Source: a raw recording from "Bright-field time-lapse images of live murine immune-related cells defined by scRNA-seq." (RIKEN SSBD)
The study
Single live mouse cells were filmed in bright field, then isolated by an automated cell picker and profiled by single-cell RNA sequencing, which gave each cell its type. One set covers three cell lines (T cell, leukemia, hematopoietic progenitor), apparently imaged as a mixture (inferred from the file name); another covers primary blood CD4+ T, CD8+ T and B cells.

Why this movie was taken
It is one of many single-cell recordings in a collection linking label-free images to sequencing-defined cell type; it was not chosen for a particular event. This cell was typed as the leukemia line. Greyscale transmitted light, Nikon Ti2-E inverted microscope, 20x objective, one focal plane; brightness is optical contrast and depends on focus, not a reporter. 30 frames, 1 min apart, 0 to 29 min. The field is 32 x 32 µm, enlarged 4x from 100 x 100 px (0.08 µm per pixel as shown), with fixed contrast and no averaging. The crop appears re-centred on the cell in each frame (inferred), so travel across the dish cannot be read. No treatment or control is recorded; medium, temperature and substrate are unknown.

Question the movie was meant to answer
What do the outline, internal texture and motion of this one live cell look like over 29 min, and do they change?

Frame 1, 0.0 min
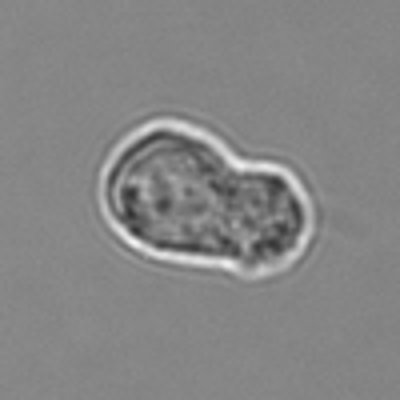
This is a single living mouse leukemia cell, a blood-lineage cell that needs no firm attachment to change shape. Its outline is set by the actomyosin cortex, a thin contractile actin layer under the membrane, working against internal pressure and a large, relatively stiff nucleus. In related leukocytes, uneven cortical tension drives polarisation, blebbing and amoeboid crawling within minutes, so one-minute sampling can follow such remodelling but would miss the fastest blebs. With no label or treatment, the movie probes the cell's spontaneous behaviour, and contrast comes from refractive differences.

The cell is already far from round: it is about 16 µm long, with a broad lobe joined to a smaller one through a shallow waist, indented mainly on one side. The broad lobe probably holds the nucleus, since a curved boundary encloses a smoother area with a few dark spots that could be nucleoli. The smaller lobe is more granular, as expected if displaced organelles and vesicles crowd there. This asymmetry favours a polarised cell, although late division or two touching cells cannot be excluded from one frame. The continuous, sharp margin suggests an intact membrane. Which lobe leads, if either, cannot yet be told.

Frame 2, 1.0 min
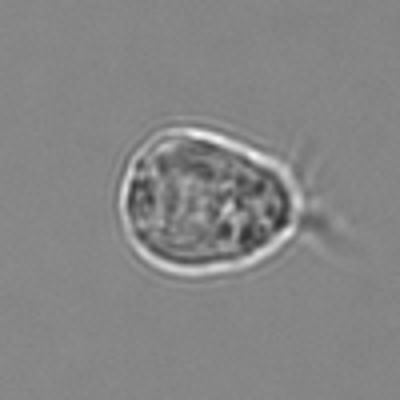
The cell is drawing its rear forward. Against the fixed background pattern, which lets travel be read despite the re-centred crop if the stage stayed still, the broad lobe's outer edge has advanced about 2.5 µm toward the smaller lobe, whose own far edge has held its place. The waist is gone and the two lobes have merged into one egg-shaped body about 14 to 15 µm long. This fits cortical contraction behind a stationary front, with the contracted band at the waist relaxing as contents pass. Loss of the waist, with no boundary left between the lobes, argues against late division or two touching cells.

The cell keeps its polarity, with coarse granules still crowded into the narrow end, which is the leading end for this step. Faint, out-of-focus streaks now fan out beyond it, where only a dim smear was visible before. Their place ahead of the moving body makes thin membrane projections more likely than trailing retraction fibres. The curved boundary and dark spots attributed to the nucleus are less distinct, so the nucleus may have shifted, turned or left focus.

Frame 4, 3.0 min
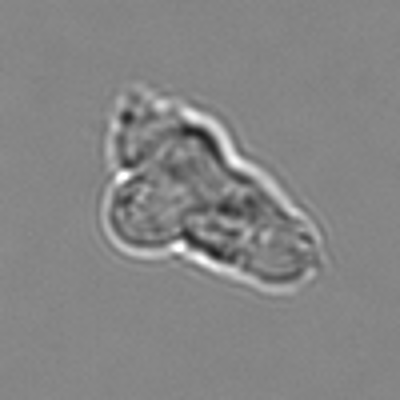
The cell is crawling toward its former narrow end and protruding strongly there. By 2 min its body is nearly round, about 12 µm across, while a smooth, granule-poor bulge and a rougher, beaded projection extend out of focus from that end. The bulge resembles a bleb, in which pressure pushes membrane outward where the cortex is weak or detached; the rougher one may be an actin-rich ruffle. Against the fixed background the cell's centre moves about 3 µm in this first minute and 5 µm in the next.

By 3 min the cell spans about 20 µm and is in focus as a rounded lobe, a ruffled lobe and a long arm containing granules. The arm lies over and beyond the place of the smooth bulge, and the ruffled lobe near that of the beaded projection, so the bulge has probably filled and extended while the body advanced past the ruffle. The trailing edge has come forward by nearly 6 µm. Sharp notches flank the rounded lobe at the back, suggesting a contractile constriction with cytoplasm squeezed past it into the arm.

Forward movement led by the protrusions fits amoeboid crawling better than apoptotic blebbing, and no fragmentation is visible.

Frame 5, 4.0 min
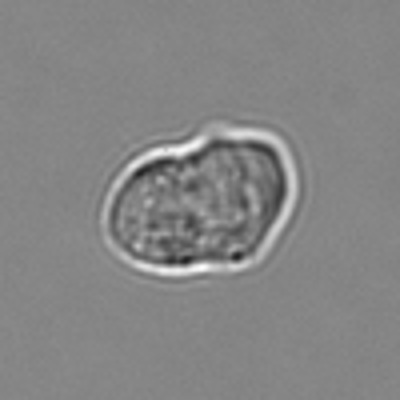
The cell gathers itself into a compact form while keeping the ground it has gained. Within a minute the ruffled lobe and the narrow tip of the granular arm have been taken in, leaving a smooth, bean-shaped body about 16 µm long. Against the fixed background the leading margin is as far forward as before, the trailing margin has come up by about 1.5 µm, and the leading end has broadened on the flank beside the arm. The arm was therefore only partly withdrawn: the body has largely moved into and beside it. The likely mechanism is actin reassembling beneath the protruded membrane, with myosin II contracting the ruffle and the rear and driving cytoplasm forward. Part of the change could come from the cell turning.

The sharp notches have relaxed to a shallow dent on one flank, which may be a remnant of the constriction. Beside it sits a small, dim bump, either a protrusion remnant or a new one. Granules are now spread through much of one half, while the other is smoother with curved internal bands, perhaps a nuclear edge or membrane folds.

The same end has led since the start, so this is compaction within a directed crawl. The smooth margin and lack of fragments make apoptotic blebbing less likely.

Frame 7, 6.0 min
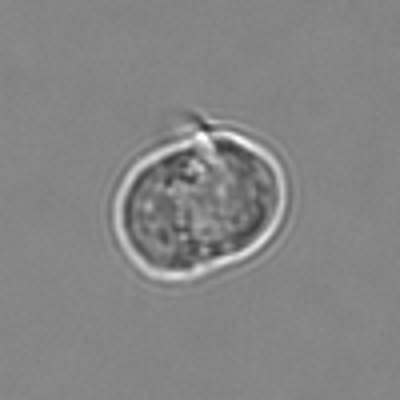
The cell keeps rounding up mainly by pulling in its rear, then starts a small, narrow protrusion at 6 min instead of another large lobe. Against the fixed background the trailing margin advances about 3 µm over these two minutes while the leading margin gains only about 1 µm, so the crawl is slowing as the back catches up. By 5 min the flank dent and its dim bump are gone, leaving a smooth oval about 14.5 µm long. The cortex has probably evened out its tension, though slight flattening persists on the opposite flank. By 6 min the body is about 14 by 12 µm.

A thin structure about 3 to 4 µm long now crosses the margin near the former bump, on a flank and not at the leading end. It is bright over the body and dark outside. That reversal suggests it tilts through the focal plane, so it could be an actin-supported spike, a membrane fold or a retraction fibre; attached debris is also possible. Because the margin was smooth at 5 min, it is not simply the old bump persisting, although rotation could have hidden it.

Granules gather near its base, perhaps by flow or rotation. The intact outline still argues against cell breakdown.

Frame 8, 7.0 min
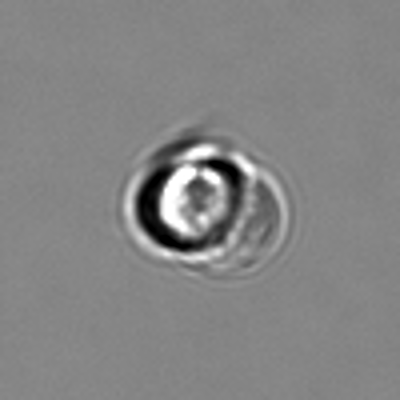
The cell has abruptly divided itself into a compact, probably taller body and a thin, clear lobe, and its footprint has shrunk by about a fifth, to roughly 13 by 10 µm. The body, now only about 9 µm across, bends light strongly into a thick dark rim around a bright centre, whereas the crescent-shaped lobe beside it is pale, smooth-edged and almost free of granules. The smaller footprint supports a rise in height. Cortical contraction probably gathered the nucleus and organelles into the body, leaving fluid cytoplasm in a broad bleb or a thin, actin-supported sheet. Alternatively, the cell has tipped upright; a focus shift exaggerates the body's contrast but would not alone create this two-part form. The crescent lies on the side toward which the cell had been crawling, but neither margin has moved more than about 0.5 µm against the fixed background, so travel has stalled.

The narrow spike is no longer distinct; a broader, blurred structure lies along the same flank, probably a fold or tilted protrusion.

Condensation beside a clear blister could also signal early death, so the case against it is weaker. Both outlines remain continuous, and recovery would favour reversible contraction.

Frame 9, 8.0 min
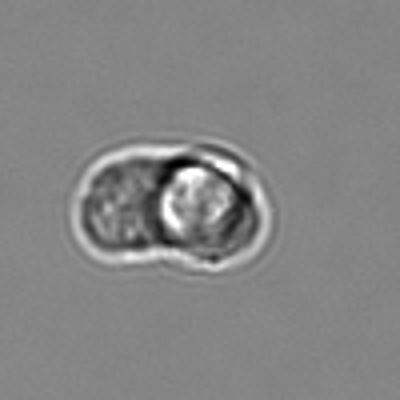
The cell is reversing the condensation seen at 7 min: its tall, compact part has shifted about 4 µm toward the side of the clear crescent, and the cell has lengthened to about 16 by 10 µm. The granular lobe behind it is not a new protrusion. Against the fixed background its outer margin has moved by only about 0.5 µm, so mottled cytoplasm now lies flat over ground the compact body covered a minute ago, while the opposite margin has advanced about 2 µm. Contents were probably released from the contracted body as cortical tension there relaxed, or a tall cell has tipped over toward the crescent.

The compact part keeps a bright centre, but its thick dark rim has weakened, consistent with it becoming flatter. The former clear lobe now appears only as a narrow, striped margin, probably because the body has moved into or over it. A bright fold persists along the adjacent flank, and a shallow waist marks the opposite flank, recalling the two-lobed form at 0 min.

This recovery, with one continuous outline and a footprint back near its size at 6 min, favours reversible contraction over early death. The small advance is on the side that led earlier, so the movie does not show a switch of front here.

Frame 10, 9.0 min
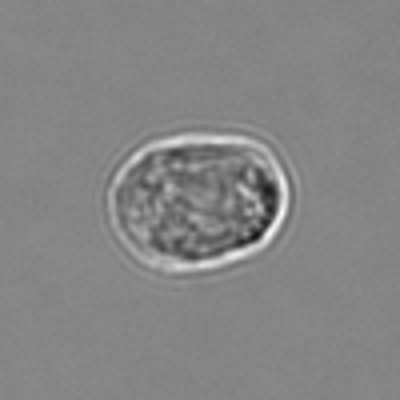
The cell has merged its two parts back into one smooth oval, about 14.5 by 11 µm, completing the recovery that began at 8 min. The waist and the fold on the opposite flank are gone, so cortical tension has probably evened out around the cell, with the constricted band relaxing and the excess membrane smoothed or drawn in.

The compact body no longer stands out: its bright centre and thick dark rim have given way to low-contrast mottling, while the footprint is nearly unchanged. This fits a raised or tipped body settling flatter and its contents spreading, although a focus change could weaken the contrast too. A smoother central area with faint curved bands may be the nucleus, with granules around it. A dark edge beside bright granules persists at the former compact end, perhaps a remaining thick or sloping region.

The continuous margin and restored form make early death less likely still. No protrusion is visible now, so the cell shows no clear front.

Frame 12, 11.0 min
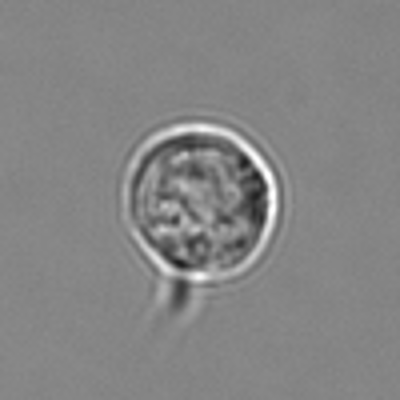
The cell finishes rounding up and then sends out a new narrow protrusion. Its body changes from an oval to about 13.5 by 11.5 µm at 10 min and about 12 µm across at 11 min, while its footprint shrinks only slightly. This fits increasingly even cortical tension, though the cell may also be turning.

At 10 min the margin is smooth; by 11 min a blurred, granule-poor process extends at least 3 µm from one end of a flattened flank and fades as it leaves the focal plane. The cortex may have opened locally to a pressure-driven bleb, or actin may be building a tilted projection. A retraction fibre or a fold rotated into view is also possible.

Coarse granules crowd the half nearest its base, leaving a smoother central area, probably the nucleus. Nearly round bodies also accompanied protrusion at 2 and 6 min, suggesting that rounding builds pressure for renewed extension, but three cases do not establish a cycle.

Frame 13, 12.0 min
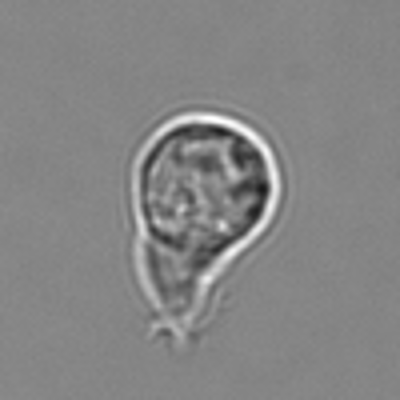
The cell has grown its narrow process into a broad, tapered extension, giving it a teardrop form about 18 µm long. The extension is about 6 µm wide at its base and now largely in focus, so part of its apparent growth may be a tilted projection swinging into the focal plane. Dark patches on one flank of the body stay in place, arguing against a large rotation.

The body shrinks only slightly, to just under 12 µm across, as some cytoplasm probably flows into the extension. A curved dark edge crosses part of the neck, and most coarse granules remain behind it, perhaps held back by the nucleus or a cortical constriction.

The taper and frayed tip, with short fine threads, make the simple bleb proposed at 11 min less likely and favour actin-supported protrusion. Against the fixed background the tip advances several micrometres while the far side of the body follows in the same direction by only about 1 µm. A trailing uropod pulled out behind a departing body would show the opposite, so this end is probably a new front. It points away from the direction of the cell's first crawl.

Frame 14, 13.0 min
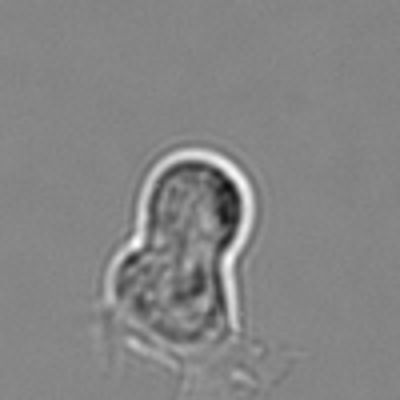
The cell is pouring its contents into the new front, becoming an hourglass in one minute. The rounded body has narrowed from just under 12 to about 9 µm across, while beyond a waist of about 7 µm the former taper has swollen into a granular lobe roughly 10 µm wide. Against the fixed background the rear edge has advanced by less than 1 µm while the cell's centre has moved nearly 2 µm forward, so contents move ahead of an almost stationary rear. The body's shrinkage behind the notch suggests that cortical contraction squeezes cytoplasm, and perhaps the nucleus, through the neck. Lymphocytes in other studies crawl through a similar constriction ring. The dark patch on the body's flank persists, so rotation alone is an unlikely explanation.

Faint sheets and ridges, partly out of focus, now fan out beyond the filled lobe to the crop edge. Lying ahead of the advancing cell, they are probably actin-supported lamellae or ruffles, although adhering threads remain possible. Forward filling, new protrusion and forward movement together support this end as the front, and any barrier holding granules behind the neck was temporary.

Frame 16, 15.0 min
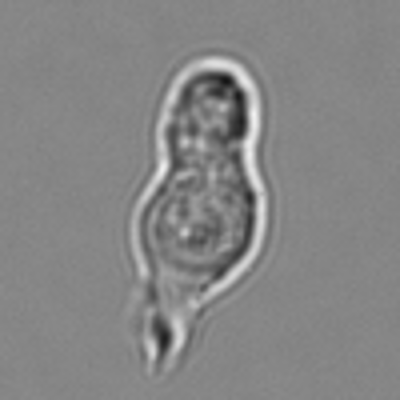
The cell is carrying its transfer of contents further, now into a clearly polarised, three-part form. By 14 min the ruffled sheets have vanished and the filled lobe ends in a smooth, pale-rimmed cap, probably ruffles withdrawn or overtaken by a pressure-driven bulge. By 15 min this end has drawn out into a thin, forked process about 3 µm wide, taking the cell to roughly 24 µm, its longest so far. Against the fixed background the tip has advanced about 7 µm in that last minute and the rear edge about 2 µm, so the front is extending faster than the rear follows.

The former body keeps shrinking, from about 9 to 7 µm across, behind a neck of about 6 µm. Curved rings appear in the front lobe at 14 min, and by 15 min a round boundary about 8 µm wide, enclosing spots that could be nucleoli, lies in the broad middle. The nucleus has therefore probably moved past the constriction, leaving granules and dark material crowded behind. In crawling T cells, too, the microtubule-organising centre sits behind the nucleus, in the uropod [PMC2808253].

The cell's centre has moved forward about 5 to 6 µm since 13 min, which establishes this end as the front. The forked process could be an actin-supported pseudopod; an adhesion at its tip is possible.

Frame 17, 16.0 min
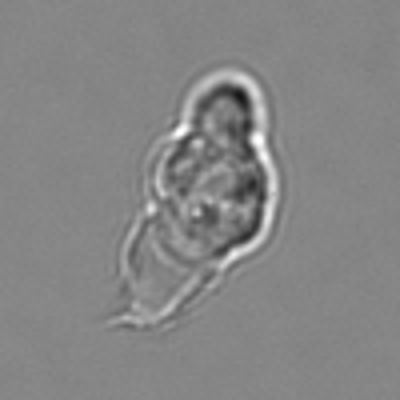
The cell keeps emptying its rear and widens its front as the tip draws back. Behind the constriction, the rear lobe has shortened from about 8 to 5 µm and lost most of its bright granules, while the neck has sharpened into notches on both flanks. This fits continued cortical contraction driving cytoplasm forward, although some of the shortening could be tilt.

At the front, the forked process has given way to a pale, granule-poor lobe about 7 µm wide. Its smooth sides suggest pressure-driven blebbing, but a thin lamella is possible; the short thread at its tip could be a projection or an adhering fibre. Curved bands separate it from the granular body, and a narrow clear crescent lies outside a similar band along one flank. In other blebbing cells, membrane lifts off and leaves the old cortex behind as such a band; nuclear edges or folds could look alike.

The whole cell is slightly shorter, about 22 µm: against the fixed background its tip lies about 3 µm behind the forked process of 15 min, while the rear edge has come forward by about 1 µm. The cell's centre stays nearly in place, so contents are being redistributed over ground already gained.

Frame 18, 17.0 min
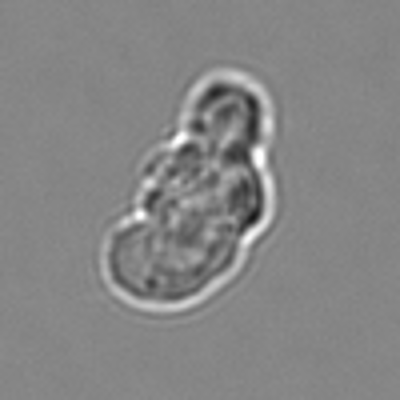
The cell is now filling its front lobe with granular cytoplasm. The pale, roughly 7 µm lobe has become a rounded one about 10 to 11 µm wide, with mottled material and a dark granule near its tip. The curved bands at its base no longer form a clear barrier. If they were old cortex left by a bleb, that cortex has probably broken down or been passed, although the cell may have turned. The smooth, rounded margin and loss of the tip thread favour pressure-driven expansion over a thin lamella.

A second constriction, about 8 to 9 µm wide, now notches both flanks behind this lobe, so contractile cortex probably pinches the cell at two levels. The rear lobe has stopped shortening, at about 6 µm, so cytoplasm filling the front probably came mainly from the middle. The clear flank crescent has become narrow and beaded, as expected if cortex is re-forming and wrinkling membrane there. The cell shortens to about 20 µm as its front broadens.

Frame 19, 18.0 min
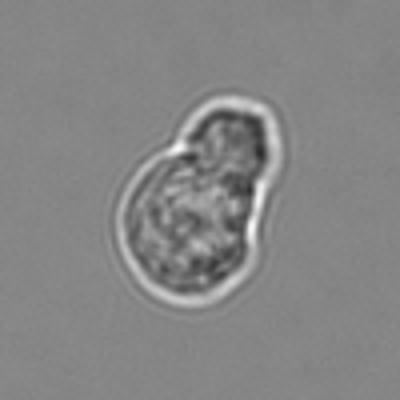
The cell has merged its middle and front into one rounded body about 11 µm across, while its rear lobe stays pinched off. The front constriction I noted at 17 min has disappeared, so contractile tension there was short-lived and has probably relaxed or spread. On the flank that carried the beaded crescent, the margin has moved outward and become smooth, with faint bands just inside it. Renewed pressure probably unfolded the wrinkled membrane there. The opposite flank has lost its bulge and flattened, suggesting that cytoplasm shifted sideways, although some turning is possible.

Granules now mottle the whole merged body, and no nuclear boundary can be traced. The rear neck persists at about 7 µm, with dark material still beside it, arguing against a large rotation. Overall length falls from about 20 to 17 µm, and the fixed background shows how: the front margin has drawn back about 2 µm while the rear edge has stayed put. The cell is therefore giving up part of its latest protrusion before its rear has followed, and forward transfer has paused. It keeps its front–rear asymmetry but is compacting.

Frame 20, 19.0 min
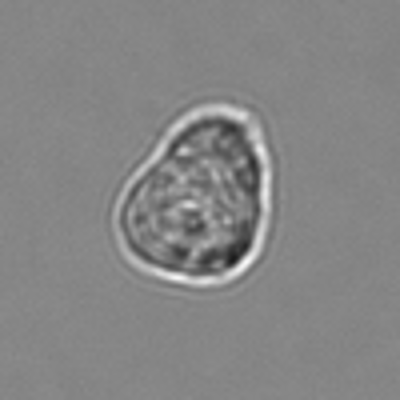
The cell has released its rear constriction and pulled the pinched-off lobe forward into the body, ending the hourglass form it had held since 13 min. Against the fixed background the rear margin has advanced about 2 µm while the blunt front margin has stayed where it was, so the rear came to the body. The sharp notch on one flank has opened into a shallow dip and the opposite flank is now gently convex, while the neck has widened from about 7 to 9 µm. The cell is now a pear about 14.5 µm long and 12 µm across, with the rear as its narrow end.

The footprint shrinks by about a tenth as the cell shortens, so this is mainly reshaping. Myosin tension at the neck has probably relaxed or spread around the cortex, and contraction of the rear would complete the step of extension, filling and rear retraction that began at 11 min.

The dark material beside the neck has dispersed, and a dark patch now sits at one corner of the front, so granules have probably moved or the cell has turned. The front carries no protrusion at this moment, but the rear retraction confirms the direction of the step.

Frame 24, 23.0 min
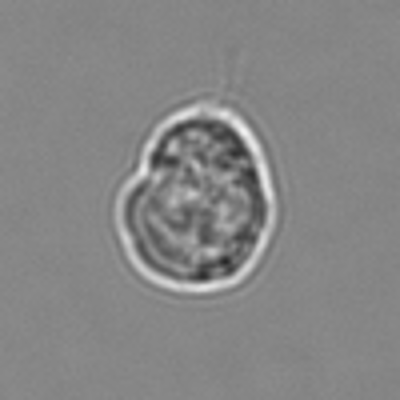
The cell keeps crawling in the same direction in a compact form, then begins to constrict again on one flank. Against the fixed background its front and rear margins both advance about 5 to 6 µm between 19 and 23 min, a little over 1 µm per minute, without any large protrusion. It goes from pear to straighter-sided oval by 21 min and rounds to about 13 µm by 22 min. By 23 min a shallow dip has deepened into a notch near the site of the earlier neck and the cell is about 15 µm long. The opposite flank stays convex, so local cortical contraction, or a lobe swelling beside a stiffer zone, is more likely than a complete ring.

At 22 min a thin, pale, granule-poor bulge lifts from the opposite flank. By 23 min it has a normal rim with granules behind it, as in a small bleb that refilled or withdrew. The curved band inside the notched lobe could be a nuclear edge or old cortex.

Fine threads extend from the rear at 20 min, are not visible at 21 min, and return at 22–23 min. Between 22 and 23 min they lengthen as the rear margin recedes while their outer ends hardly move, so they are probably retraction fibres left by the advancing cell.

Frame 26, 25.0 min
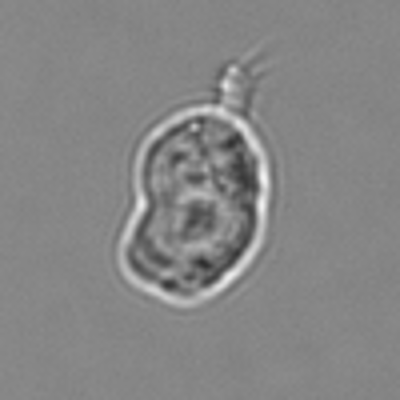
The cell is stopping its advance, constricting again and shifting contents toward its rear, while that end builds a thicker process. Against the fixed background the front margin gains about 1 µm by 24 min and then holds, and by 25 min the rear margin has moved back by about 0.5 µm. At 23–24 min the notch cuts one flank about 5–6 µm from the rear end; by 25 min it lies nearly 8 µm away, and a slight dent on the opposite flank gives a waist of about 9.5 µm. The lobe behind it has broadened as the opposite lobe narrowed. This fits the contractile cortex moving or re-forming farther forward while cytoplasm flows back, although turning could contribute.

The faint threads sharpen into a paired stalk by 24 min, then a beaded stub about 3.5 µm long and 2 µm wide, with forked threads at its tip. Their outer ends stay near one place, as expected of retraction fibres held to the surface. The thickening stub suggests that cytoplasm or gathered membrane is now entering along them, though tilting into focus may exaggerate this. With the advance halted, a reversal of polarity is possible. Rounded bands in the larger half may outline the nucleus around a dark nucleolus, suggesting it has not passed the waist.

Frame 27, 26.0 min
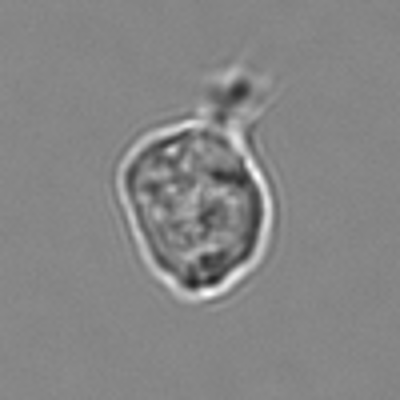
The cell has reversed its movement: it has released its waist and is shifting contents toward its former rear, which is now its broad end. Against the fixed background the former front has drawn back about 2 µm while the former rear has moved outward about 1 µm. The notch has smoothed into a nearly straight flank, and a shoulder bulges beside the process, while the opposite end has tapered around a cluster of dark granules. Cortical tension has probably moved from the waist to that tapering end and squeezed cytoplasm away from it. The cell shortens from about 16 to 14.5 µm, so this is compaction as well as flow.

The beaded stub has become a broader, blurred structure with a dark core, and the margin draws inward on one side of its base. It may be swelling or ruffling as material enters, but tilt out of focus could also widen it. A broad end that bears the process and leads the movement makes reversed polarity likely; adhesion of the old threads may help by anchoring this end. The nuclear bands are lost in mottling, so the nucleus has probably shifted or the cell has partly turned.

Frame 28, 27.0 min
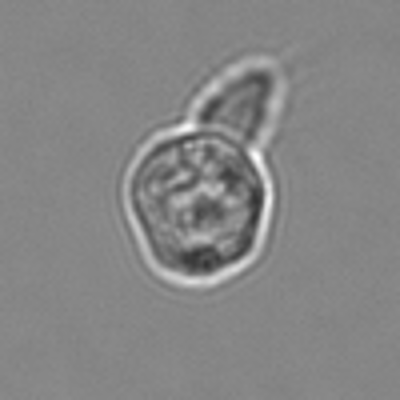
The cell has inflated the small process at its former rear into a clear lobe about 7 µm long and 6 µm wide at its base, while the body has shortened from about 14.5 to 12.5 µm. Against the fixed background the opposite end has drawn in by nearly 3 µm toward the lobe, and the body loses roughly as much footprint as the lobe gains. This fits cortical contraction pushing fluid cytoplasm outward; in other cells, bleb inflation at the front is likewise matched by retraction of the back [PMC9337749].

The smooth, nearly granule-free lobe is still separated from the granular body by a continuous curved band. As suggested for the 16-min bleb, this band may be old cortex left behind as membrane lifted off and holding organelles back; a nuclear edge or overlap of a tilted lobe could look similar. The taper and faint thread at the tip suggest some actin support or tethering, so a pure bleb is not certain. Dark granules remain at the opposite end, arguing against a large rotation.

The cell as a whole has now moved about 5 to 6 µm back along its path since 25 min, counting the new lobe, so its polarity has reversed for the moment.

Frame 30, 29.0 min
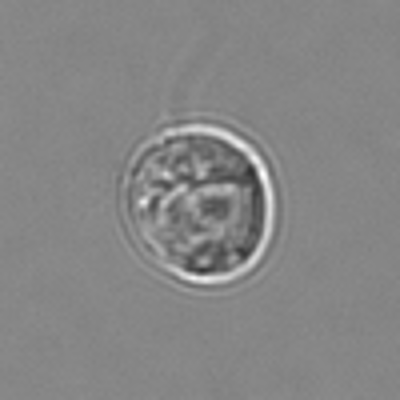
The cell has taken back its clear lobe and ends the recording nearly round. By 28 min the lobe is a stub about 2 µm long on a broad shoulder, and mottled cytoplasm replaces the sharp band at its base; by 29 min the cell is about 13 by 11.5 µm. Against the fixed background the lobe shrinks into the body while the opposite margin shifts less than 1 µm, so the body has not followed the lobe. Cortex probably re-formed under the lobe's membrane and contracted, while the old barrier broke down. The reversal seen by 27 min was therefore not sustained.

A faint, out-of-focus streak about 8 µm long now leaves the margin near a small step. It may be a retraction fibre left where the lobe had reached, or a thin, tilted protrusion. The rim is weaker on that flank, so the cell may be sloping or turning. Curved bands enclose a smoother area around a dark spot, probably nucleus and nucleolus.

Over 29 min this cell has crawled to a point about 16 µm from its start, in a first run, a turn, a second run and a short reversal. It never fragmented, so it behaved as a live, contractile amoeboid cell whose fronts last for minutes and are then replaced.

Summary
This mouse leukemia cell crawls by repeated shape change, probably because its contractile actomyosin cortex sets internal pressure and local weakening or actin growth lets the membrane move outward. The fixed pattern in the background lets travel be read despite the re-centred crop, if the stage stayed still. The cell first runs about 13 µm in 6 min toward its initially smaller lobe, extending protrusions to about 20 µm at 3 min and then drawing up its rear. It stalls from 6 to 11 min; at 7 min its contents gather into a compact, strongly refracting body beside a clear lobe, recovering by 9 min. A process at 11 min then becomes a new front, turned by roughly 110°. From 13 to 18 min a constriction separates a shrinking rear from a filling front, and length peaks near 24 µm at 15 min. The rear is pulled in at 19 min and the cell moves on, compact, until 24 min, about 16 µm from where this run began. It reverses by about 5 µm, extends a clear lobe at the former rear at 27 min, withdraws it and is nearly round by 29 min. Directed movement and repeated recovery argue against early death, though the forces are inferred from shape alone.

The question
The movie largely answers this. The outline changes: two-lobed at 0 min, compact body plus clear lobe at 7 min, hourglass at 13 min, pear at 19 min and nearly round at 29 min. Texture changes too, with granules crowding, spreading and entering lobes, while smoother areas, probably nucleus, come and go. Tilt and focus also affect texture, especially at 7 min, so those changes are less certain. Motion is two runs, a pause and a short reversal, ending 16 µm from the start; the fronts last minutes and are then replaced. Three other leukemia cells of the collection also change shape constantly, but each carries a knob or stalk through its recording, which this cell lacks. One progenitor and one T cell compared stay rounder. So strong shape change is shared by the few leukemia cells seen, while the lack of a lasting knob may be individual; so few cells cannot settle what is typical.

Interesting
1. The cell holds a constriction from 13 to 18 min while its contents move forward past it and the rear is then pulled in. This could be a contractile ring helping the nucleus through. I am fairly sure of the constriction and of the forward movement, but not of the nuclear passage. Labelled myosin II and DNA, with and without a myosin inhibitor, would test it.

2. Clear lobes at 16 and 27 min are bounded by curved bands, and mottled cytoplasm replaces the clear zone within a minute. The bands could be old cortex left behind by blebs. Confidence is moderate to low, because nuclear edges or overlap look similar. Fast confocal imaging of membrane and F-actin would decide.

3. Threads at the rear from 22 to 25 min keep their outer ends in place as the cell moves away, then thicken, and the cell reverses toward them. They may be retraction fibres whose adhesion anchors a new front. I am fairly sure of the fixed ends, but the causal link is a guess. Labelled integrin and F-actin, or cutting the threads with a laser, would test it.

4. The strongly refracting state at 7 min comes with a footprint about a fifth smaller and reverses within two minutes. The cell may have contracted into a taller body or tipped upright; confidence is high for the reversal, low for the cause. Three-dimensional or quantitative phase imaging could separate height from focus, and annexin V with a viability dye would check for death.

